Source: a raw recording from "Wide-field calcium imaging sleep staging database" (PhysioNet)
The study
A collection of GCaMP recordings from 12 mice at 16.81 Hz, divided into 10 s epochs that the authors scored as wake, NREM sleep, REM sleep or artefact. This is mouse Ms7; the exact genotype is not given.

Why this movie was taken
It is one recording of many in a sleep-staging database. This minute was picked to hold a change of scored state if there was one, not for what it shows, and it may be uneventful. The authors scored 0-30 s as REM sleep and 30-60 s as awake; no stimulus is mentioned. It is a single live widefield view of the whole dorsal cortex, front apparently up; single cells are not resolved. Grey level reports the GCaMP calcium signal as processed by the authors: mid-grey baseline, white +3.0%, black -3.0%, one contrast throughout; outside the brain is black. The whole-brain mean appears to have been removed, so shared slow waves are hidden and regions can look opposed. There are 504 frames over 60 s (about 0.12 s each), each the mean of 2, enlarged 4-fold. Scale not recorded.

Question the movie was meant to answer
How, if at all, do the spatial pattern and timing of cortical calcium signals differ between the scored states?

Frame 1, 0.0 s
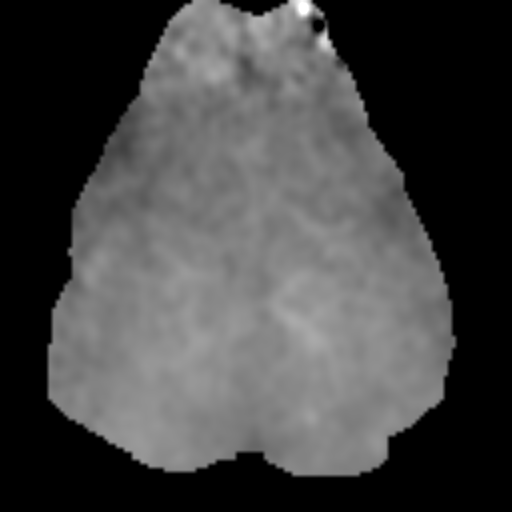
The system is the mouse dorsal cortex, both hemispheres seen from above: frontal and motor areas at the front, somatosensory cortex to the sides, retrosplenial cortex along the posterior midline and visual cortex at the back. When neurons fire, calcium enters them and GCaMP brightens, so each point sums the spiking and synaptic activity of many cells and their processes, smoothed by the indicator's slow decay. Thalamic input, links across the callosum and brainstem and forebrain neuromodulators shape these patterns. In other work, acetylcholine is high in REM while noradrenergic and serotonergic neurons are nearly silent; waking restores their firing along with sensory and motor drive. The recording asks whether that switch, scored at 30 s, changes which areas are active together and when.

The cortex is now scored as REM and shows only weak regional differences. Posterior cortex, probably visual and retrosplenial, sits slightly above baseline, while the anterolateral flanks on both sides sit slightly below, a roughly bilateral gradient. With the global mean removed, this is relative activity and cannot reveal a shared rise or fall. Thin branching lines in posterior cortex probably follow vessels, and the extreme spots at one frontal edge are probably not neural. One frame cannot identify REM.

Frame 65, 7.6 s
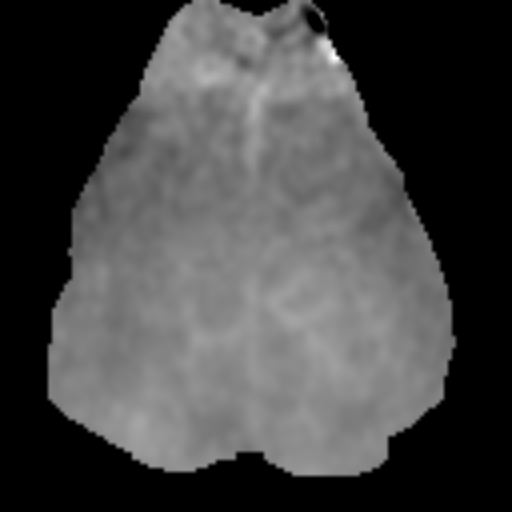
The cortex holds the same relative pattern across most of these seconds of scored REM: posterior cortex, including the presumed retrosplenial and visual areas, stays above the frontal-motor and anterolateral cortex of both hemispheres. A bias that outlasts GCaMP's decay suggests sustained regional drive. In other mouse work, visual and retrosplenial areas are relatively active in REM and motor cortex suppressed [PMC9653484], so this fits, but mean removal means anterior cortex need not be quiet. Bilateral symmetry would suit callosal or shared thalamic and cholinergic input, or slow haemodynamics. No travelling wave stands out.

The pattern breaks once, from 6.7 to 7.4 s: parietal cortex in both hemispheres drops by about 0.25% within a frame or two, while a band along the border of frontal cortex and olfactory bulb brightens and joins a bright streak along the whole midline. That T matches the rostral rhinal veins meeting the superior sagittal sinus [PMC4466257], so a brief change in venous blood, or movement from a REM twitch, is likelier than midline firing. By 7.6 s only the anterior streak, faintly present since 1.3 s, remains. The finer mottling at the frontal pole reshuffles each time, so it is probably noise.

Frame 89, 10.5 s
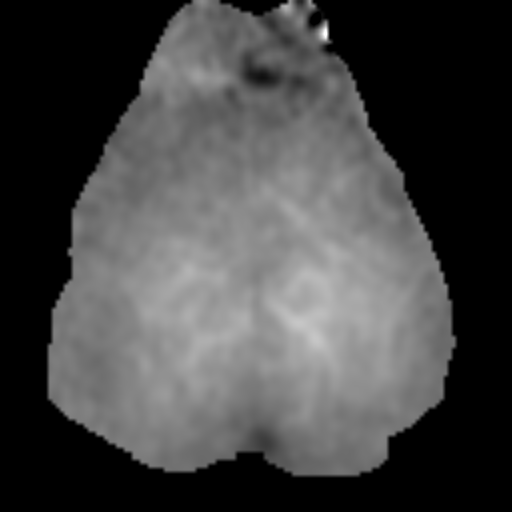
The cortex, still scored as REM, moves its relative activity peak forward from the occipital margin into medial parietal and probably retrosplenial cortex. Both hemispheres strengthen there together from about 9.1 s, one somewhat more, while the posterior midline falls below baseline. This gradual, bilateral rise in place suggests shared thalamic, callosal or cholinergic drive rather than a travelling wave. Mean removal leaves open whether the occipital margin truly quietened.

Blood is a strong rival explanation. The branching vessels brighten with the surrounding tissue, and an oblique one appears farther forward, whereas the anterior midline streak lengthens until 9.1 s and then fades. A change lasting one to two seconds, sharpest along vessels and opposite at the midline, probably includes vessel dilation or flow that haemoglobin correction missed.

The dark patch near the frontal midline deepens from 9.5 s, so not all frontal fluctuation is random noise, as I suggested; blood in a frontal sinus or slight movement is likelier than local neural silence.

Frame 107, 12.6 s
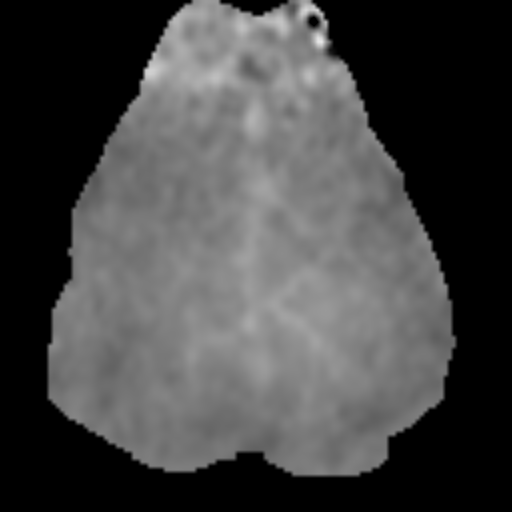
The medial parietal and presumed retrosplenial cortex ends its relatively active episode, still within scored REM. Both hemispheres hold the raised signal until about 11.2 s, then lose it together over roughly a second, leaving only a weak rise around the oblique vessels. Because the activity fades in place, withdrawal of shared thalamic or cholinergic drive fits better than a wave moving on, and an episode of about three seconds shows that regional balance shifts within REM without a scored change of state.

As the parietal signal falls, the midline streak returns, faintly at 11.9 s and along most of the midline by 12.6 s. This repeats their earlier opposition in reverse, strengthening the case for a blood-volume component from the sagittal sinus, although mean removal could exaggerate it.

The frontal dark patch shrinks while the surrounding frontal pole rises above baseline, with a sharp rear border. Sinus blood, slight movement or a separate frontal or olfactory-bulb signal could each explain this.

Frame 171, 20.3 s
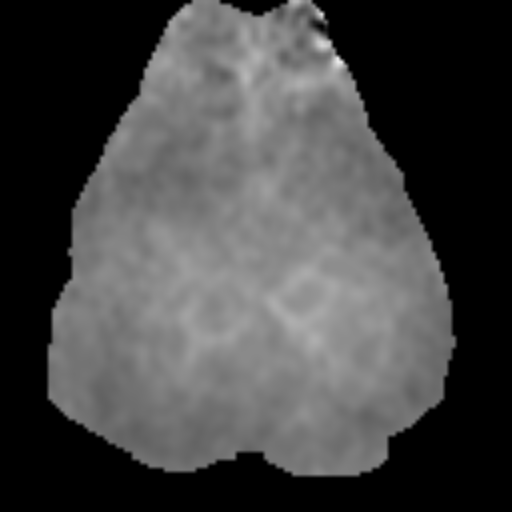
The parietal-retrosplenial cortex, still in scored REM, keeps its relative bias apart from one lapse. Both hemispheres stay modestly raised to 15.0 s, drop together by about 0.4% until 17.3 s, then rise again in place and hold from 17.8 s to now, reaching laterally, probably into posterior somatosensory cortex. Waxing and waning thalamic or cholinergic drive could do this, though the ring-like vessels brightening on both sides keep a blood contribution likely. Visual cortex and the occipital margin have meanwhile slid from above to below baseline, mostly between 9 and 18 s, so REM does not hold the whole occipital region relatively high here.

The lapse coincides with a larger frontal and midline event. A transverse band exceeds the +3% limit on one side at 15.1 s, reaches both sides and joins a bright streak along the whole midline by 15.8 s, and is mostly gone by 17.8 s. This repeats the T of veins between olfactory bulb and frontal cortex meeting the sagittal sinus, so changing venous blood or brain movement fits better than firing within the T. The region I called frontal pole is therefore probably largely olfactory bulb. The midline again opposes parietal cortex.

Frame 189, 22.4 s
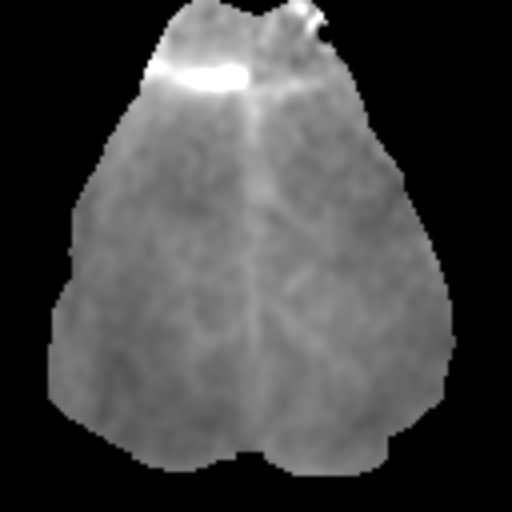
The parietal-retrosplenial cortex ends another relatively active episode, still in scored REM. Both hemispheres stay raised until 21.7 s, one more strongly, then fade in place by 22.4 s, leaving faint vessel outlines. Shared thalamic or cholinergic drive may be ebbing, though a blood contribution remains likely.

The veins between olfactory bulb and frontal cortex brighten as it falls. One side brightens faintly at 21.7 s, exceeds +3% by 22.1 s and spreads laterally by 22.4 s, when the other side and nearly the whole midline are also raised. This repeats the T shape of 15-17 s, so the event recurs within REM. Its confinement to venous anatomy argues against firing within the T, but not against a cortical change elsewhere: if cortical calcium fell everywhere, subtracting that shared fall would make a vessel without neurons look brighter. A REM twitch or breathing change shifting venous blood or the brain is another plausible guess.

I earlier called this a change in venous blood, but its direction is uncertain: blood absorbs light, so brightening could mean less blood, or overcorrection for more.

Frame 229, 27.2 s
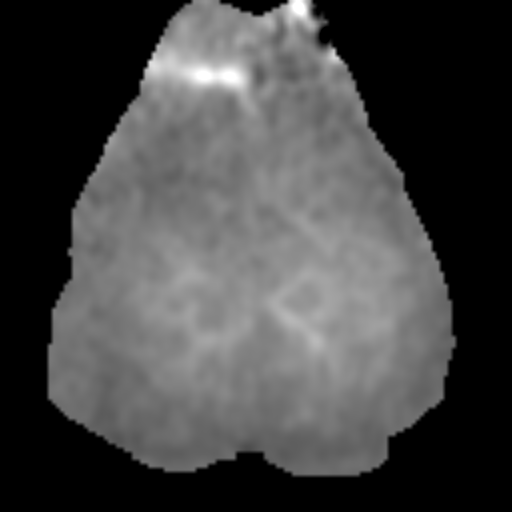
The parietal-retrosplenial cortex regains its relatively active state as the frontal venous event subsides. It sits at or below baseline from 22.6 to 25.3 s, with a slight bilateral lift around 23.3-24.1 s; it then climbs in place from 25.4 s, is mostly recovered by 26.2 s, and by 27.2 s is raised on both sides, reaching laterally toward posterior somatosensory cortex. Shared thalamic or cholinergic drive could be returning, but the sharp vessel outlines again imply a blood contribution.

The olfactory-frontal veins and sagittal sinus sustain their signal longer than at 15-17 s. The T strengthens by 23 s, dips around 24.0 s, peaks again at 24.5-25.0 s, then fades from the midline, leaving one frontal side bright. Parietal cortex mirrors both peaks and the dip without visible delay. Pulses of venous pressure or brain movement, perhaps from breathing or twitches, could drive the veins.

Mean removal is a rival explanation for the mirror: a uniform subtraction keeps the parietal-frontal contrast, but it can turn a shared cortical fall into brightening of a sinus that contains no neurons. Scoring remains REM, although 10 s epochs could hide an earlier arousal.

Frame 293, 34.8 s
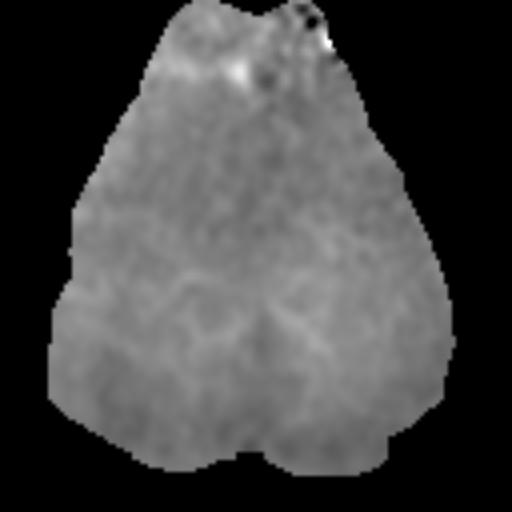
The cortex crosses the scored REM-to-wake boundary at 30 s without an abrupt regional change. Parietal-retrosplenial cortex in both hemispheres stays relatively raised, strongest around 29.7 s, softer at 31.0 s, clear again at 33.5 s and weaker by 34.8 s, while the occipital margin stays low. This bias is therefore not exclusive to scored REM. Shared thalamic or cholinergic drive could continue into waking, since acetylcholine is high in both states in other work, but slow vascular signals could also carry over, and the vessels remain sharply outlined. A global arousal response would be hidden by mean removal, and the 10 s scoring may not mark the exact moment of waking.

The frontal venous signal flickers on one side: the band returns at 29.7-31.0 s, shrinks to a spot by 32.3 s and partly returns at 34.8 s. The midline sinus stays quiet, so the two are not always coupled, as I implied. The spot's dark neighbour favours slight movement of a vessel.

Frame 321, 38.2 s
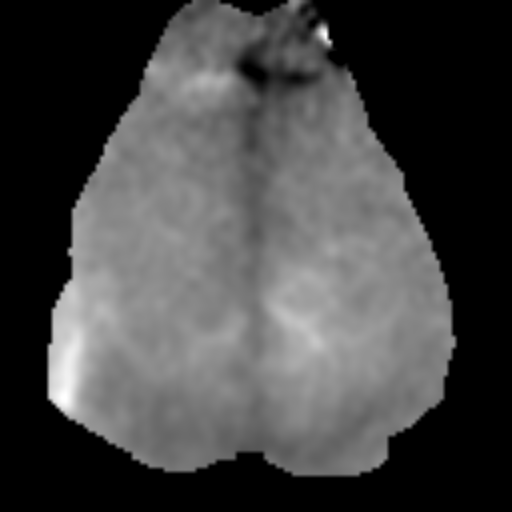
The venous system reverses its signal in scored wake, while the parietal-retrosplenial bias briefly strengthens around 36 s and then weakens in one hemisphere. The frontal band is nearly gone at 35.4 s; within half a second the junction of olfactory-frontal veins and sagittal sinus dims, with one frontal branch, the midline and the rear end near the presumed confluence, which is lowest at about 36.3 s. The junction reaches the −3% limit by 36.5 s, and almost the whole sinus is dark by 38.2 s. REM brightened this same T, so its venous blood or position has probably changed. In other mouse work, cerebral blood volume falls from REM to waking [PMC7758068], which fits if brightening reflected overcorrection, but the direction remains uncertain.

From about 36.9 s the junction and sinus also flicker two to three times a second, their fastest sustained fluctuation so far. That is too fast for vessels changing calibre and suggests the brain moving, perhaps with breathing or waking body movement. One hemisphere's posterolateral edge brightens over the same seconds, starting about a second after the junction darkens, then weakening at 37.4 s and climbing steadily. Its position at an edge on one side only also favours movement over auditory or other lateral cortical firing.

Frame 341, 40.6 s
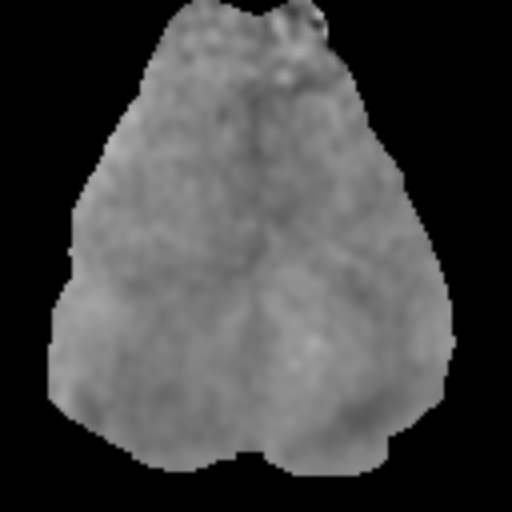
The venous system recovers from its dip, and the cortex flattens to its weakest regional contrast for several seconds, still in scored wake. The olfactory-frontal junction is darkest at about 38.5 s, when the rear end of the midline, probably near the sinus confluence, dims again. The sinus then clears first along its rear length, keeping a dark anterior segment until 39.7 s that is faint by 40.6 s. Pressure or blood volume returning to baseline fits this, as does the brain settling after movement.

The posterolateral edge stays bright through 39.7 s, after the junction has begun to recover, then collapses by 40.6 s. That argues against a close coupling of the two, though one movement bout with different local effects could still explain both.

Parietal-retrosplenial cortex, raised mainly in one hemisphere, fades in place after 39.4 s. On that side a posterior band, probably lateral visual cortex or a nearby vein, darkens from 40.2 s. The loss of parietal bias could reflect waking, but similar lapses occurred within REM.

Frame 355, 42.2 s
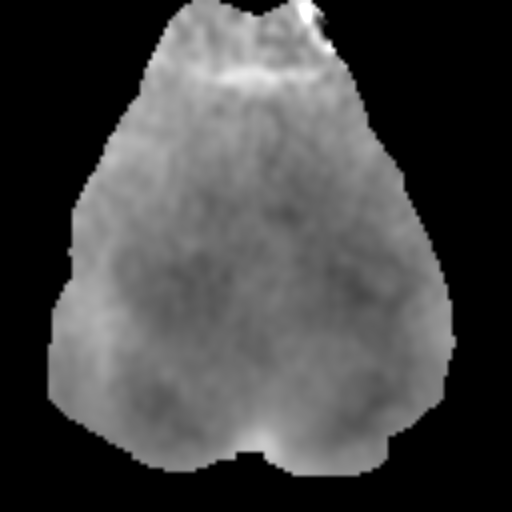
The parietal and probably somatosensory cortex now falls below baseline in both hemispheres, reversing the bias that dominated scored REM. This continues the decline that began about 39.4 s: the signal slides steadily through the flat pattern of 40.6 s into paired low patches, lowest so far at 42.2 s, while frontal and lateral margins become relatively high. The posterior dark band now has a partner in the other hemisphere, so a vein on one side alone, as I suggested, explains it less well. A slide over three seconds could be falling shared drive. Alternatively, waking movement could raise blood volume in somatosensory cortex, as locomotion does in other mouse work [PMC11931294], and undercorrected absorption would darken it. Mean removal could also turn unequal shared changes into this centre-edge contrast.

The olfactory-frontal veins brighten from about 41 s and strengthen through 42.2 s, as does the posterior midline near the presumed sinus confluence. The sinus between them rises too, but only far enough to lose the dark trace it carried at 39-40 s. The whole venous path is therefore changing together, whether through blood, movement or the subtraction of a cortical fall. It also shows that frontal venous brightening is not specific to REM.

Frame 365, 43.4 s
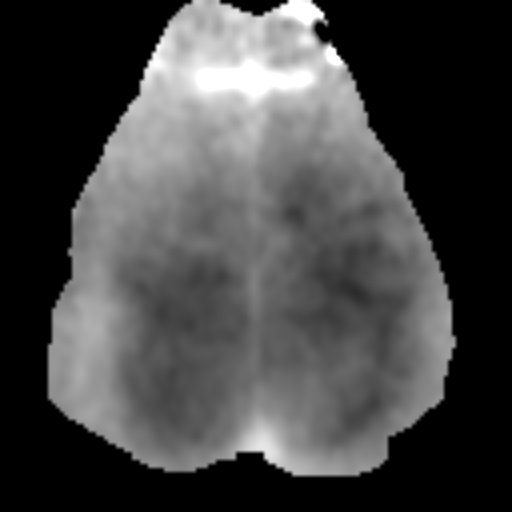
The parietal and somatosensory cortex sinks further below baseline in both hemispheres, still in scored wake, and the low zone extends over presumed visual cortex and forward into medial motor cortex on one side. The decline is gradual until about 43.2 s, then steepens abruptly. Fine branching lines within it darken most, where vessels brightened with parietal cortex during REM, so changing blood volume probably contributes; arteries dilating with waking movement could do this. Falling shared thalamic drive remains possible.

The olfactory-frontal veins flicker in their brightest segment, then exceed +3% across both sides between 43.2 and 43.4 s, as the whole midline sinus becomes visible. Its steady rise from the dark trace of 39-40 s has now carried it above its surroundings, first at the front from about 42.6 s. In other mouse work locomotion lowers blood volume in the large veins beside the sinus before raising it in cortical vessels [PMC11931294], so bright sinus and dark cortical vessels could both be simple absorption. A jump within 0.2 s across veins, midline and cortex is fast for blood volume alone, so brain movement probably adds to it. The T and its opposition to parietal cortex therefore occur in both scored states.

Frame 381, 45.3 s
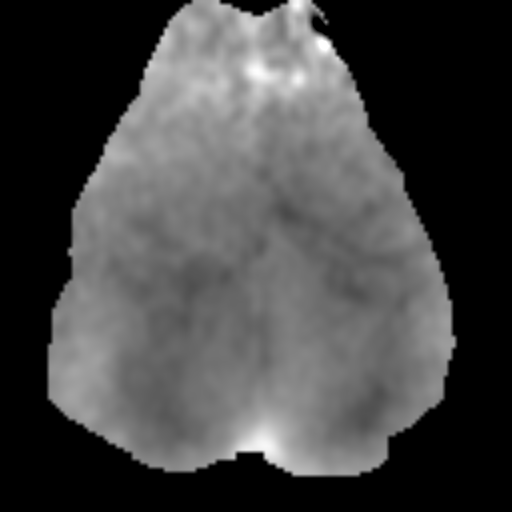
The parietal and somatosensory cortex ends its low episode in scored wake: both hemispheres reach their lowest around 43.5-44.0 s, then rise in place toward baseline over about a second and a half, one faster than the other, though lateral parietal and posterior patches remain low. Shared thalamic drive returning or movement-related blood volume subsiding could each explain this. One hemisphere keeps a thin oblique dark line from medial motor cortex toward somatosensory cortex as its surroundings recover, so the motor spot within the low zone is probably part of a vessel, not a separate patch of quiet cortex.

The venous signal shifts before it fades. One frontal branch weakens from 43.8 s and is lost by 44.4 s, while the anterior sagittal sinus peaks around 44.0-44.4 s and the other branch lasts until about 45.0 s. Blood carried from branch to sinus could give this order, but the direction of flow in the front of the mouse sinus is unsettled, with forward flow there suggested by its calibre [PMC4466257], and the one-sided loss also suits brain movement. The presumed confluence stays bright throughout while the sinus clears, so the posterior signal probably has a partly separate local cause.

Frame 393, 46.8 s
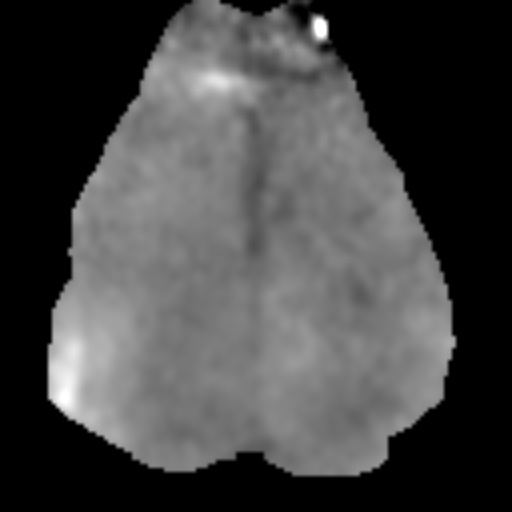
The parietal and somatosensory cortex finishes recovering in scored wake, climbing in place in both hemispheres until only faint vessel-like spots stay low at 46.8 s. Returning shared drive or subsiding blood volume still fit equally well, and no REM-like parietal bias has reappeared.

The venous system reverses again. The presumed confluence fades from 46.0 s and is gone by 46.8 s, while the sagittal sinus darkens unevenly from 46.0 s and is clearly dark along its anterior length by 46.8 s. The frontal signal switches sides between 45.8 and 46.0 s, exceeds +3% at 46.3 s, then drops within about 0.2 s. By 46.8 s one branch is bright and its partner dark, a speed and opposition that favour brain movement over blood draining along the vein.

One posterolateral edge brightens from 46.3 s as the sinus darkens. A similar combination appeared at 37-38 s, so the link I weakened at 40.6 s regains support, probably through recurring waking movement, though lateral cortical firing cannot be excluded.

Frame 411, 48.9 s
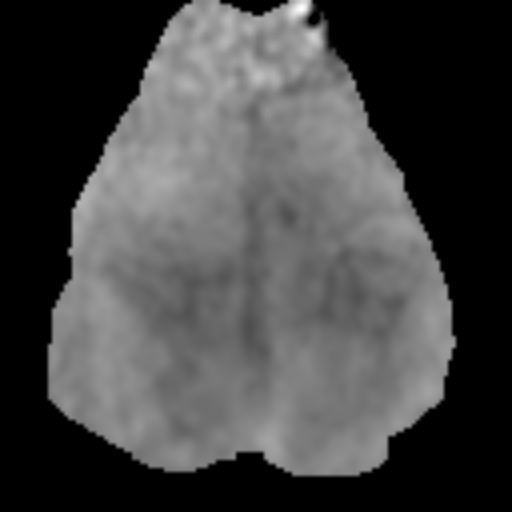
The parietal and somatosensory cortex enters a second low episode in scored wake. One hemisphere declines from about 47.5 s, the other follows clearly by 48.2 s, and both are low in place by 48.9 s, while frontal-motor cortex is relatively high. Branching vessels again darken most, so movement-related blood volume may contribute, as may falling shared drive. This centre-low pattern has now recurred in wake but did not stand out in scored REM; one minute cannot make it a state marker.

The sagittal sinus is dark along most of its length by 47.1-47.8 s, then fades from the front, staying low farther back as parietal cortex sinks. Their opposition is therefore not a fixed rule, as my earlier notes implied.

The frontal branches lose most of their contrast by 48.2 s, but the posterolateral edge stays bright until then and collapses by 48.5 s. It also outlasted the frontal signal at 39.7 s. Its abrupt, one-sided loss favours the brain settling after movement over calcium decay.

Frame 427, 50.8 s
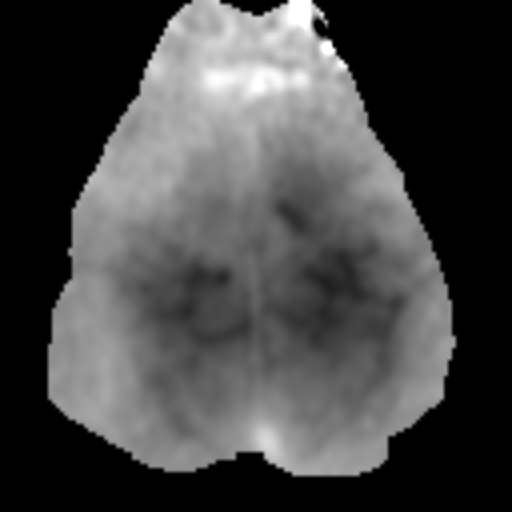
The parietal and somatosensory cortex deepens its second low episode in scored wake, and it does so in steps. Both hemispheres dip slightly at about 49.4 s, ease, drop more by 50.1 s, pause, then drop again to their lowest at 50.8 s, about 1.6% below baseline, with one side extending into medial motor cortex. The branching and ring-like vessels darken most, including the oblique motor vessel, so arteries dilating with waking movement could contribute, with undercorrected absorption masking calcium. A fall in shared thalamic drive remains possible, and mean removal may lift the frontal and lateral margins.

The olfactory-frontal veins brighten at the same three moments, near 49.5, 50.2 and most strongly at 50.8 s, weakening between. The presumed confluence fluctuates similarly, which weakens my claim of a separate posterior cause. Steps shared by veins and cortex within about 0.1 s are too quick for a vascular response to calcium, so they suggest pressure pulses or movement reaching both, or a shared signal split by mean removal. The sagittal sinus loses its dark trace after 49.9 s and becomes a faint bright line by 50.8 s. This largely repeats 43.4 s, so vessels, sinus and parietal cortex probably share one recurring waking event.

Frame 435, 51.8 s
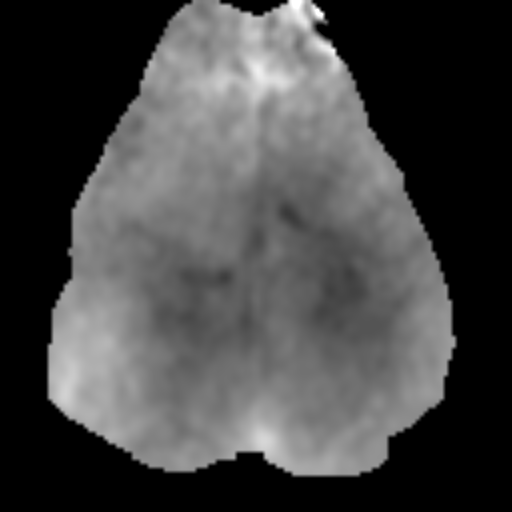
The parietal and somatosensory cortex begins leaving its second low episode in scored wake. Both hemispheres stay deeply low until 51.2 s, then rise in place, with the largest step between 51.4 and 51.7 s; one remains lower at 51.8 s, and the oblique motor vessel stays dark. Subsiding blood volume or returning shared drive could explain the slower part.

The olfactory-frontal veins peak above +3% at 51.2-51.4 s, as the anterior sagittal sinus brightens, then collapse in the same step as the parietal rise. GCaMP decay or venous drainage alone would hardly reset such distant structures together, so sudden brain movement probably contributes.

The sinus then splits, its anterior part still faintly bright at 51.7 s while its middle darkens, so it does not act as one unit. The same posterolateral edge brightens from about 51.4 s, its third pairing with sinus darkening, which strengthens the case for recurring waking movement; lateral cortical firing remains possible.

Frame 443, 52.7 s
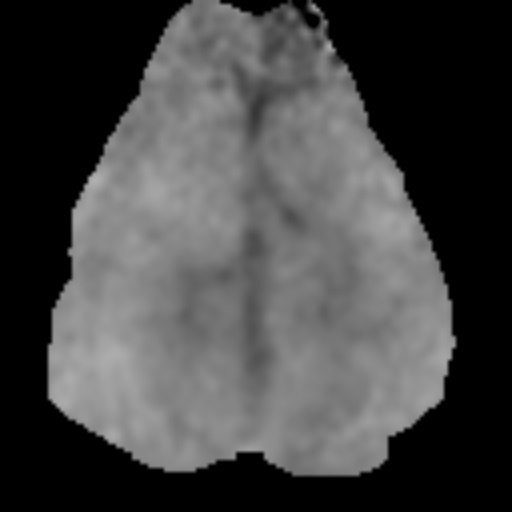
The parietal and somatosensory cortex completes most of its recovery in scored wake, as the sagittal sinus turns dark along its length. Both hemispheres rise in place until only faint vessel-like traces stay low, so returning shared drive or subsiding blood volume remain equally plausible. The first low episode also ended with sinus darkening, which suggests a repeated vascular rebound, perhaps after movement.

The sinus darkens first in its middle and rear, then at the front by 52.4-52.6 s. A change carried backward by flow from the frontal veins fits poorly, but the order does not exclude flow altogether, since anatomical work raises the possibility that blood runs forward in the front of the mouse sinus and backward behind [PMC4466257]. The junction exceeds +3% at 51.9 s, flickers, and goes from bright to dark between 52.4 and 52.7 s; such speed again favours some brain movement.

The posterolateral edge fades from 52.2 s as the sinus darkens further, weakening the pairing I proposed. The oblique motor vessel now appears to join the sinus, so it is probably a bridging vein, not one of the dilating arteries I suggested.

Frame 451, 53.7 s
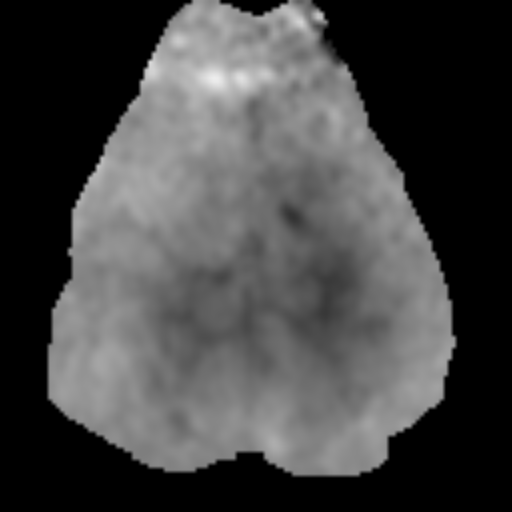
The parietal and somatosensory cortex enters a third low episode in scored wake, before it had fully recovered from the second. Both hemispheres darken gradually from 52.8-53.1 s, then one falls more steeply by 53.6 s and reaches forward into medial motor cortex by 53.7 s. The ring-like and branching vessels again darken most, so rising blood volume with undercorrected absorption remains plausible, as does falling shared drive.

The olfactory-frontal veins change over the same second. One branch stays dark until 53.2 s, while its partner climbs from below baseline at 52.6 s to clearly bright by 53.3 s, and the brightness crosses the midline by 53.7 s as the sinus loses its dark trace except for a short anterior stub. Veins and cortex start to move within about 0.2 s of each other, so neither can be said to lead. A common source, such as movement, venous pressure or a shared signal split by mean removal, fits better than one driving the other.

The oblique vessel's lateral segment deepens while its link to the sinus mostly fades, so it now follows nearby cortex more than the sinus. That leaves my bridging-vein identification less certain.

